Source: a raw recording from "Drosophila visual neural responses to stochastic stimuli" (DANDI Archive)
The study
The authors altered ion channel expression in single cell types of the Drosophila motion-detection circuit to ask how the timing of excitatory and inhibitory inputs sets the speed tuning of motion detection. T4 (light edges) and T5 (dark edges) are direction-selective; Mi1 is one of the excitatory inputs to T4.

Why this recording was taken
It is one of many, across manipulated and control flies; nobody chose it for what it shows, so it may be uneventful. A living female fly overexpressing the potassium channel slowpoke in Mi1 was imaged by two-photon microscopy (930 nm) in the optic lobe. T4 and T5 carry GCaMP6f, brighter when calcium rises. Left: fluorescence, fixed contrast. Right: dF/F against each pixel's 25th percentile in this clip, -35.7% (black) to +433.7% (white), so mid-dark is no change. 195 frames, 0 to 59.69 s, about 0.31 s apart, each averaging 4 raw frames (stated rate 13 Hz; a 3 Hz header is taken as an error); only raw frames 1-780 of 12762. Already motion-corrected, so black margins and jumps can occur; stripes or uniform flicker are probably stray stimulus light. 1 px smoothing; scale not recorded; orientation may be rotated or mirrored. The session included isolated bars, but stimulus times are not stored.

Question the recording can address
Where and when does calcium in T4 and T5 change during this part of the session, if at all?

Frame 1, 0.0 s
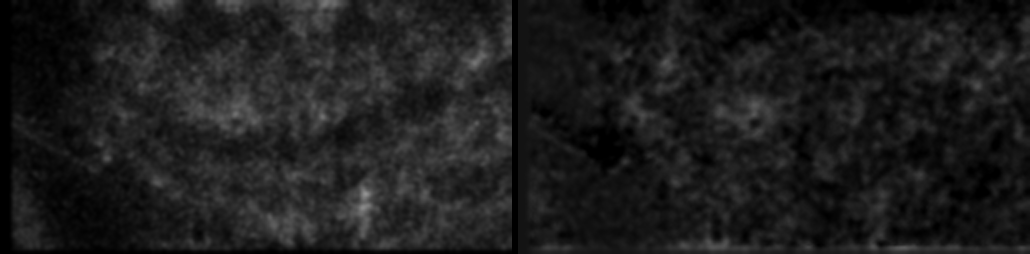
T4 and T5 neurons are the first strongly direction-selective cells in the fly's motion pathway. From other work, T4 dendrites in the medulla compare Mi1 and Tm3 excitation with flanking, differently timed inputs, including inhibition; T5 does the equivalent for dark edges in the lobula, using Tm-cell inputs. Both send axons to the lobula plate, where four layers each prefer one motion direction. When a preferred edge passes, the cell depolarizes, calcium enters and GCaMP6f brightens.

Here Mi1 carries extra slowpoke, a calcium-activated potassium channel that should hasten repolarization and so probably alters the timing of T4's excitation. T5, which does not rely on Mi1, is a partial internal comparison. The question is how input timing sets speed tuning, though 0.3 s frames are too coarse to resolve that timing itself.

The T4/T5 processes now appear to be near rest. Their resting GCaMP fluorescence fills diffuse, curved bands of neuropil separated by a darker seam, possibly lobula plate layers, although the frame cannot prove this or separate T4 from T5. The dF/F is low and grainy, with only faint patches slightly above baseline in the more strongly labelled band; with this few photons, they could be weak spontaneous calcium or noise. No layer or column is clearly responding.

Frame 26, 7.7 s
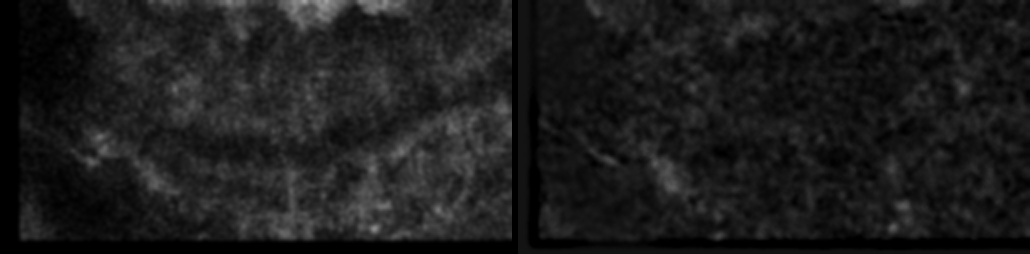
A small group of T4/T5 processes probably fired a brief calcium transient about a second into the interval. GCaMP6f rose most at one end of the upper band, with weaker spots across the seam in the lower band, and the peak had largely faded by 2.5 s. In other preparations GCaMP6f decays over a few hundred milliseconds, so this peak fits a short depolarization rather than sustained drive. Activity in a few columns is what a local edge would evoke, but spontaneous input could do the same, and the stimulus times are unknown.

Both bands also brightened diffusely at about 1.2 s and then dimmed slowly, reaching their lowest level near 6.8 s. That is far slower than one transient, so it reflects either waning low-level drive or a gradual settling of focus. Around 3.4 s processes on both sides of the seam at the same end rose again, about as strongly in the lower band as the first event, so these columns were driven more than once.

From about 5 s the neurons stayed mostly near baseline. One modest patch at the opposite end of the lower band at 7.7 s may be another local response; it was gone within about half a second. Nothing sweeps across columns, and no effect of slowpoke can be inferred.

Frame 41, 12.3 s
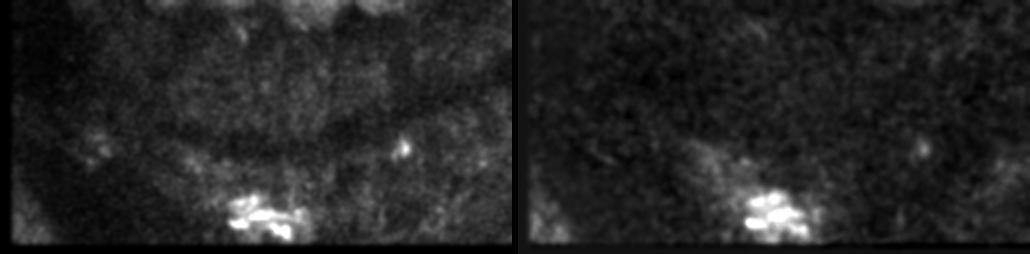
T4/T5 neurons have become clearly active, first in local bursts and then in an advancing front. At 8.3 s two clusters in the lower band lit up, and by 8.6 s a thin arc across the seam had joined them, roughly in register. This fits retinotopically matched processes sharing a local input, though not proven to be the same cells. The clusters fell to near rest over about 1.5 s, while one compact seam-side spot, perhaps a terminal, kept rising to a peak near 9.8 s and stayed raised until about 10.8 s, suggesting repeated or prolonged drive.

A new response then began at the lower band's starting end at 11.4 s and was strong there at 11.7 s. It had moved farther along by 12.0 s, and by 12.3 s formed the strongest response so far near the band's middle, on the side away from the seam, as the starting end dimmed. Consecutive frames show one continuous front, which separate local events would not easily produce, so an edge or bar crossing neighbouring columns is the likeliest cause. In the five other flies recorded in this dataset, controls included, strong T4/T5 activity also appears at about this time, which favours a shared visual stimulus over spontaneous events. The upper band's silence at 12.3 s argues against a global flash or focus change.

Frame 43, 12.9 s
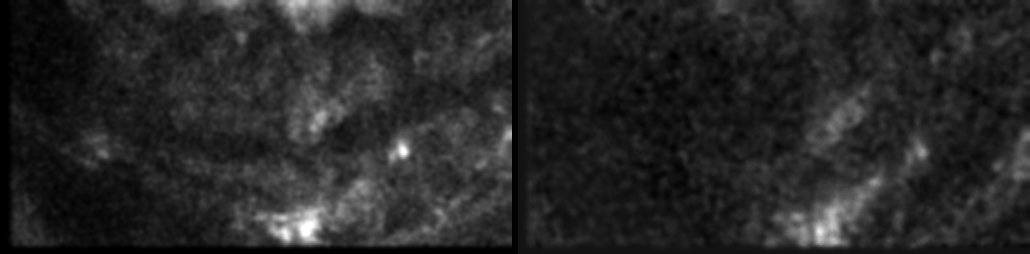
Activity is now travelling through neighbouring T4/T5 processes. In the lower band, the cluster that was strongest at 12.3 s dimmed as adjacent processes farther along lit up at 12.6 s. By 12.9 s a weaker response reached farther still, as an oblique strip toward the compact spot. This continues the direction seen from 11.7 to 12.3 s. Resting landmarks on either side stayed nearly in place, so the activity moved rather than the tissue. Columns map visual space, so an edge or bar crossing the eye now looks more likely than separate local events, though stimulus times are missing.

Across the seam, the upper band, silent at 12.3 s, responded modestly at 12.6 s, and its active patch then extended the same way. It may be another layer or compartment driven by the same stimulus, perhaps less well matched to its direction. The rapid dimming behind the front fits brief calcium entry in each cell, but says nothing specific about slowpoke.

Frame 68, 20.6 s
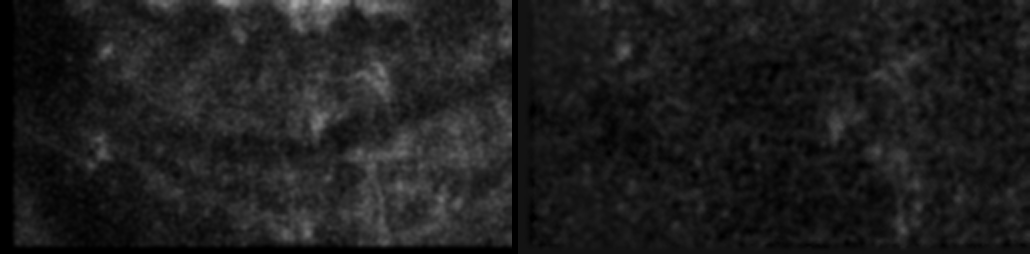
The wave of T4/T5 activity ran out along the lower band. By 13.5 s the strongest cluster had nearly gone dark, while the compact spot and a row of spots beyond it, along the seam-facing edge, reached their peak, so the response had moved on in the same direction. A star-shaped patch in the upper band was active with them. All were fading by 14.2 s. In the band's middle each site stayed above half its peak for only about 0.6 s, which fits brief drive to successive columns plus GCaMP6f decay. By 15.4 s nearly all processes were back near baseline.

Faint light outside the labelled tissue rose between about 9 and 13 s and then stayed up. If this is stray stimulus light, the visual field brightened as the wave passed, which makes a light edge driving T4 the better guess; T4 is known to prefer brightening and T5 darkening [PMC5582866].

A weaker, scattered phase followed. One tapered patch in the upper band brightened at 16.3-16.6 s, faded, then was active again at 19.4 and 20.3 s. Separate spots joined it briefly: one in the lower band near 20.0 s and one at the starting end of the upper band, strongest at 20.3 s. At 20.6 s a thin process crossing the lower band and a forked one across the seam stand out, probably neurites of one or a few cells, although a slight focus shift could contribute. With no ordered sweep, these could be weak responses to another stimulus or spontaneous activity.

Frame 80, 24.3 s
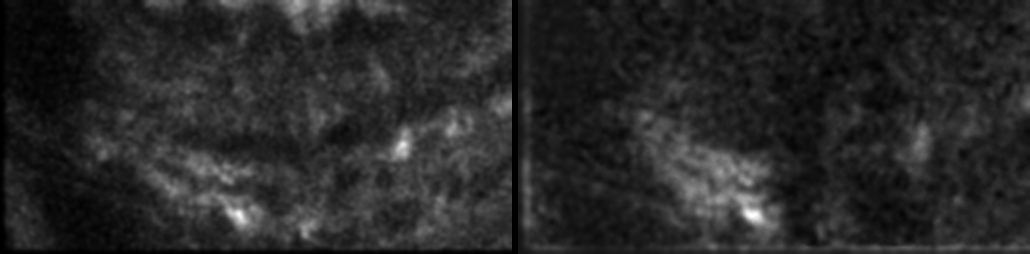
T4/T5 neurons have gone from near-rest to a second strong, ordered response. Activity was almost absent at 21.2 s. By 22.2 s a small spot in the upper band was lit, with weak activity in the lower band beyond its middle, and by 23.1 s the upper-band response had spread toward the seam while a lower-band cluster joined it, roughly in register, as matched inputs to two compartments could produce.

At 23.7 s a narrow oblique strip of processes became active near the starting end of the lower band, as did a separate compact spot along the seam-facing edge. By 24.3 s the strip had widened into a broad field, strongest at its advancing edge and weaker behind, as expected if newly driven columns join while earlier ones still clear calcium. The upper band's first patch had faded, so a slight tissue shift cannot explain this.

The shift from band end toward middle repeats the order of the wave at 11.4-12.3 s, about 12 s earlier, in the same direction, so a repeated moving edge or bar is likely. Faint light outside the labelled tissue, which rose around the first wave, has been falling since about 21-22 s. If it is stray stimulus light, the field is now darkening, and T5, which prefers dark edges, is the better guess for this response.

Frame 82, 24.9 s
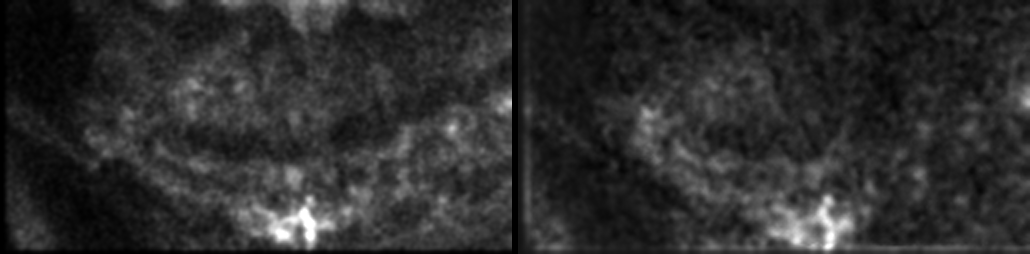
The T4/T5 response keeps travelling along the lower band, now concentrated on the side away from the seam. The leading spot of 24.3 s gave way by 24.6 s to a stronger cluster farther along, and by 24.9 s the strongest signal had reached a branched process at its far side, probably the arbor of one or a few cells. As in the first wave, brief, sequential drive to neighbouring columns remains the best reading, and the activity runs at the same depth in the middle of the band.

Unlike the first wave, the columns behind do not return to rest. Processes at the starting end fell from their 24.0 s peak but then levelled off well above their level at 23 s, and weak signal is spreading through the upper band. Either a weaker, longer drive follows the front or focus has shifted; the frames do not separate these.

The compact seam-side spot faded, while a neighbour farther along peaked at 24.6 s and a spot at the band's far end stayed bright. This second site, shifting the same way, could reflect another edge of the stimulus or a compartment with a different map.

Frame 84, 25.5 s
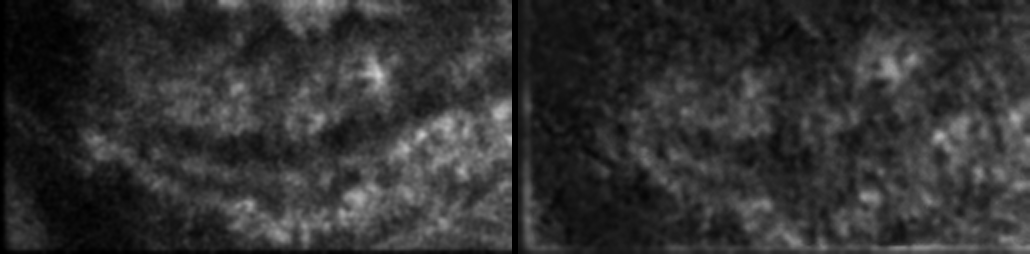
The T4/T5 wave is still advancing along the lower band but is losing contrast. The branched process that dominated at 24.9 s had faded to a thin trace by 25.2 s, while a string of compact spots farther along, perhaps terminals, became active. By 25.5 s only one of them remained modestly raised, and the strongest lower-band signal lay near the far end. This handover fits brief drive reaching successive columns, though a small focus change may have hastened the fall.

Across the seam, a star-shaped patch of the upper band lit up at 25.2 s, roughly in register with those spots, and was still rising at 25.5 s. It probably belongs to one or a few cells in another layer or compartment that view a similar part of the scene.

Behind the front, weak signal persists rather than dying away: the lower band's starting end holds the raised level it reached after the wave passed, and the middle of the upper band is slowly climbing. No new wave began there. Broad, low-level activity left in the wake of the front differs from the first wave, after which the same columns fell silent. A slight focus shift may contribute.

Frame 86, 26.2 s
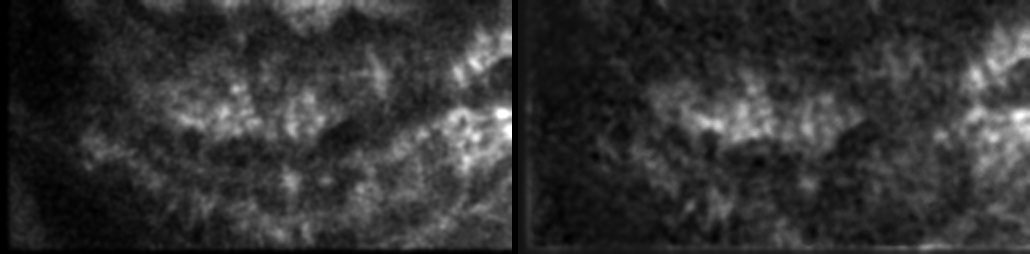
T4/T5 neurons have switched from a fading, narrow wave to strong activity at two well-separated sites at once. By 25.8 s, processes at the lower band's far end and those facing them across the seam had become strongly active. The lower-band part lies in the wave's direction of travel, so the mild brightening at 25.5 s was probably its leading edge.

A broad stretch of the upper band nearer its middle also lit up at 25.8 s. By 26.2 s it was slightly stronger and included a second cluster farther along, while the star-shaped patch was fading and most of the lower band stayed only weakly raised. This site lies behind the wave and lacks a comparably strong lower-band response, so one narrow edge does not easily explain it. A second edge, a new stimulus or layers preferring different directions could.

The seam's sharper outline suggests some focus shift, but such uneven, sustained brightening is probably mainly calcium.

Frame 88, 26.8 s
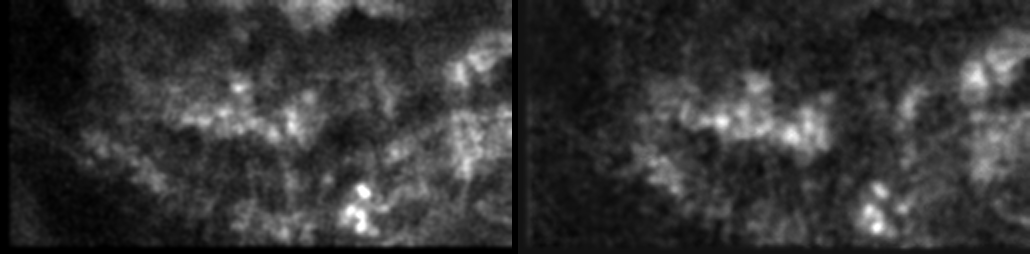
T4/T5 activity is now prolonged in the upper band, while a few lower-band cells have joined abruptly. The upper band's middle stretch has stayed active for about 1 s, longer than one GCaMP6f transient would be expected to last, so drive is probably continuing. Both of its clusters kept strengthening together from 26.2 to 26.8 s, the later one catching up with the first without the first dimming. This is recruitment in place rather than a travelling edge, unlike the sweep in the lower band, where each site fell as the next rose.

In the lower band, a compact group of spots went from near baseline to strongly active within 0.3 s and stayed so, with a small neighbour joining by 26.8 s. It occupies nearly the same place as the cluster that fired at 8.3-8.6 s, so the same one or few cells may be responding again.

The far end's lower-band processes dimmed, while those across the seam stayed active and sharpened into bright spots. This opposite behaviour argues against focus drift alone. A modest patch at the lower band's starting end also strengthened, though no new sweep is established.

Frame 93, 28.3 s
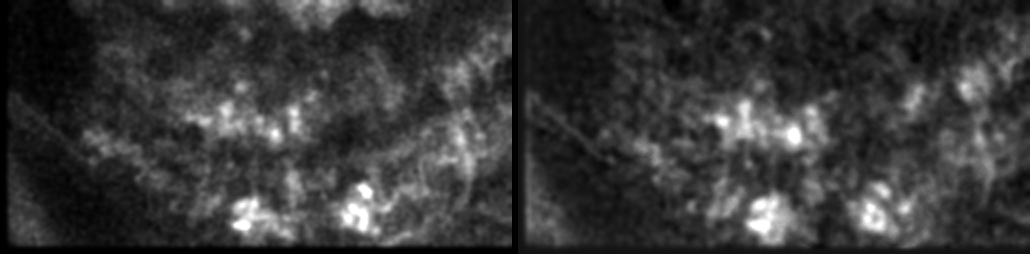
T4/T5 neurons in the middle of the upper band are being driven persistently rather than swept in sequence. Their activity strengthened to a peak near 27.4 s and only partly faded by 28.3 s, with one compact spot still strong. The same spots stayed active for over a second, so slow or repeated stimulation, or sustained spontaneous drive, fits best. In four of the five other flies from this dataset, whose ordered waves fall at similar times to this fly's, T4/T5 neurons were quiet at this point. That weakens the case for a simple response to the shared stimulus, though one control fly was also active then.

From 27.1 s, thin neurites stand out crossing the seam between the two bands. They are probably T4/T5 processes linking compartments, which would explain the in-register responses, though a focus shift may help reveal them.

Near the lower ends of some of these neurites, a cluster rose from about 27.4 s and became strong by 28.3 s, possibly newly driven cells in matching columns. The neighbouring compact group dipped at 27.1-27.4 s and recovered at 27.7 s, through renewed drive or focus change, so its activity was not steady. Toward the far end, a seam-side upper-band spot flared briefly at 27.7 s.

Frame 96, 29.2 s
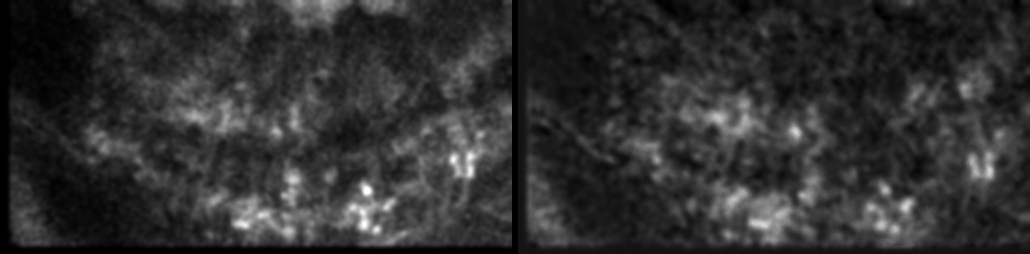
The persistent T4/T5 activity in the middle of both bands is winding down, while a few cells toward the far end have newly been driven. In the upper band, the compact spot and its neighbours faded gradually over about 0.9 s, slower than one brief transient would be expected to decay, so input is probably tapering off rather than stopping at once.

The lower-band cluster dropped sharply by 28.6 s, just as thin neurites crossing the seam replaced a rounded patch. That patch returned at 29.2 s, implying a temporary focus change, yet the cluster stayed well below its 28.3 s level, so much of its calcium fall is probably real. The compact group's dip at 27.1-27.4 s, which also coincided with neurites appearing, now looks more like a focus effect.

Toward the far end of the lower band, paired processes became strong at 28.6 s and remained active at 29.2 s, probably branches or terminals of one or two cells. Nearby upper-band patches weakened, and no ordered sweep links these sites.

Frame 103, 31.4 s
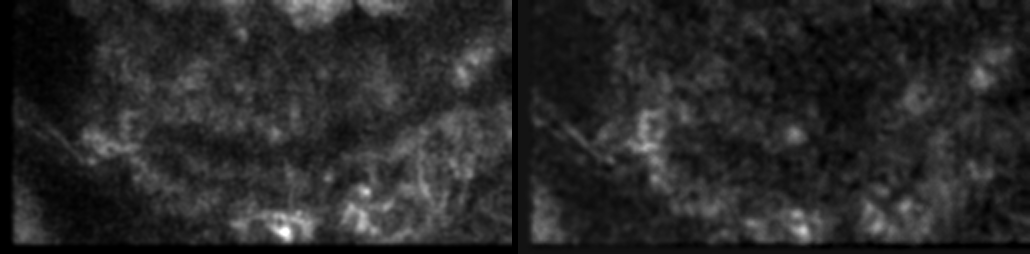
T4/T5 neurons in the middle of the upper band have mostly returned toward rest, completing a decline that began around 28 s. The activity faded over about a second after 29.2 s, so drive probably tapered off there. Lower-band cells keep calcium raised longer: their middle cluster and compact group weakened unevenly, and a small spot is still prominent at 31.4 s.

The paired far-end processes and the upper band's compact spot both dimmed by 29.8-30.2 s, reappeared at 30.8 s and dimmed again at 31.1 s. Their shared timing, with neurites visible when the pair is missing, points to focus shifts more than repeated firing. The pair's return was weaker, however, so its calcium probably fell too.

At the far end of the upper band, a patch strengthened from 30.2 s, peaked near 30.8 s and was still raised at 31.4 s, probably a local response. Processes at the lower band's starting end have just brightened beside the upper band, but focus may contribute and no new wave is established.

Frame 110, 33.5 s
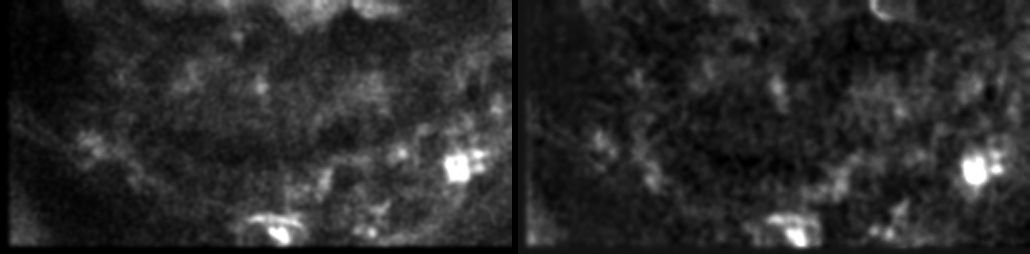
T4/T5 neurons have started a new, strong response at the far end of both bands. In the lower band a paired process, probably the one active at 28.6-30.8 s, was only modestly raised at 32.6 s, became strong at 32.9 s and passed the display limit by 33.2 s, so its true peak is hidden. Two small neighbours joined by 33.5 s. Signal rising over successive frames while surrounding tissue stayed dark fits strong, continuing depolarization of one or a few cells better than focus drift.

Upper-band patches at that end strengthened together at 33.2 s and then weakened as activity appeared nearer the middle of that band at 33.5 s. In the lower band, processes along the seam-facing edge brightened modestly at the same moment. Both bands thus shift away from the far end, but two frames cannot establish a sweep. The prominent lower-band spot, which had faded by 32.6 s, became strong again with an arched process beside it, suggesting renewed drive, although a focus change may contribute.

Before this, a patch in the middle of the upper band flared at 32.3 s and was gone by 32.9 s, a brief local response where activity had been prolonged around 27 s. Starting-end processes dimmed, so no wave began there.

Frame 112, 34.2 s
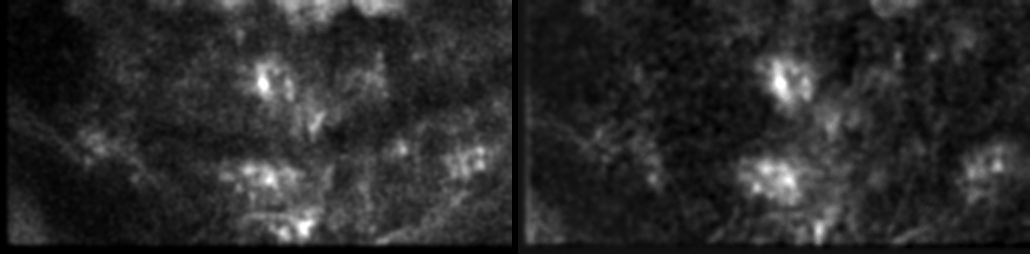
T4/T5 activity has moved from the far end into the middle of both bands, and in the lower band it now shifts toward the starting end, opposite to the earlier waves. Processes along the lower band's seam-facing edge, modestly raised at 33.5 s, strengthened and spread by 33.8 s. By 34.2 s they had dimmed while a broad cluster nearer the starting end became strong. An edge moving the other way could recruit columns in this order, but three frames and an unknown stimulus leave that tentative.

The mid-upper-band spot climbed through all three frames and gained a neighbour, probably branches of one or a few cells under continuing drive. A weaker oblique strip beside it brightened at 33.8 s and partly faded.

The far-end pair fell below the display limit by 33.8 s and was only modest at 34.2 s, so its strong drive ended soon after my last note. The arched process also vanished as thin neurites appeared, so a focus shift probably contributes at 34.2 s, though it cannot explain the rises already under way at 33.8 s.

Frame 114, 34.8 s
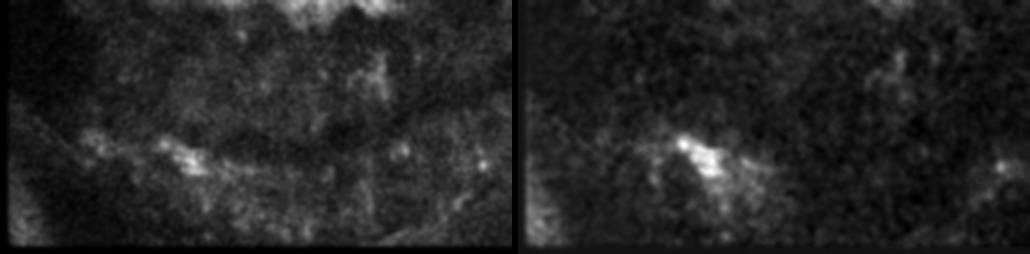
T4/T5 neurons in the lower band are now passing activity steadily toward the starting end, which strengthens the tentative reading at 34.2 s of a sweep opposite to the earlier waves. The middle cluster gave way by 34.5 s to a wider field centred on seam-facing processes farther along. By 34.8 s the strongest response had narrowed to a spot and an adjoining strip farther still, leaving only weak signal behind. Resting landmarks on either side barely moved, so successive cells are being driven rather than the tissue sliding. The front covers ground at roughly the rate of the two earlier waves, so an edge or bar moving in the reverse direction is the likeliest cause.

The front hugs the seam-facing side, whereas in this same stretch of the band both earlier waves were strongest on the far side. T4 and T5 axons sort by preferred direction into lobula plate layers, and layers 1 and 2 prefer opposite horizontal directions [PMC5582866], so two such layers within the lower band would explain the switch in depth. The movie carries no layer marker to confirm it.

The mid-upper-band cells dimmed sharply by 34.5 s and were near baseline by 34.8 s, so their drive has probably ended, although a focus change may have hastened the fall.

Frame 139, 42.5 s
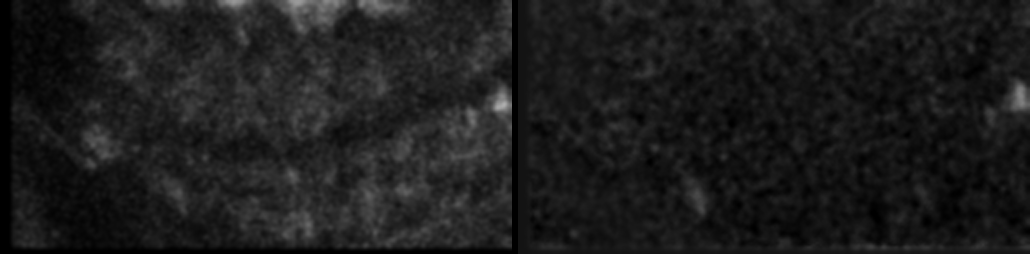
The reverse sweep of T4/T5 activity ran through to the starting end before the neurons returned to rest, with a new local response just starting now. At 35.1 s the strongest activity had become a broad oblique field of processes at the starting end of the lower band, joined by neighbours across the seam, and by 35.4 s it had narrowed to the last columns in view. Only a faint arc remained at 36.0 s. The front therefore crossed most of the field between about 33.5 and 35.4 s, after which drive stopped and calcium was cleared. Faint light outside the tissue rose as the sweep passed, as around the first wave, so if it is stray stimulus light this was probably a light edge driving T4.

At 37.2 s a modest patch on the seam-facing edge of the mid-upper band brightened, with weaker spots directly across the seam, probably matched processes sharing a local input. It was gone by 38.8 s, and both bands stayed near baseline through 41.2 s, suggesting a pause in effective stimulation, though very brief events could be missed.

By 42.5 s a compact spot at the lower band's far end had become active, along with a weak oblique strip near the starting end. The strip resembles the one that opened the wave at 23.7 s, but it is too weak to establish another sweep.

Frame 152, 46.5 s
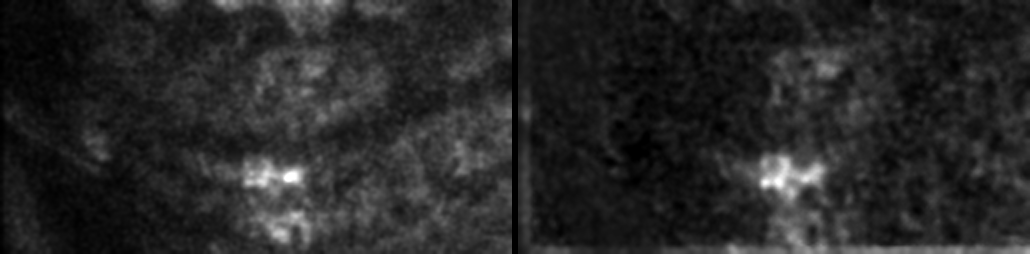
T4/T5 neurons have gone from several seconds of rest into another travelling response, now strong in the middle of the lower band. The strip and far-end spot active at 42.5 s had mostly faded by 43.1 s, so no wave followed. Both bands then stayed near baseline through 45.2 s, as expected without effective drive.

At 45.8 s a patch of the upper band on the far-end side of its middle became active. At 46.2 s it was still strong as a lower-band cluster nearer the starting end joined it, and by 46.5 s it had faded, a weaker patch nearer the starting end had replaced it, and the branched seam-facing cluster in the lower band had become the strongest site, with a second, deeper cluster beside it. Matched columns feeding several layers or compartments probably explain the rough alignment across the seam.

Over these three frames activity shifts toward the starting end in both bands, with the strongest part on the seam-facing side, as in the reverse sweep about 12 s earlier. A similar edge moving in the reverse direction is therefore likely, and the five other flies in this dataset also have strong activity at about this time. Tissue movement may add to the diffuse brightening, but is unlikely to explain these clusters.

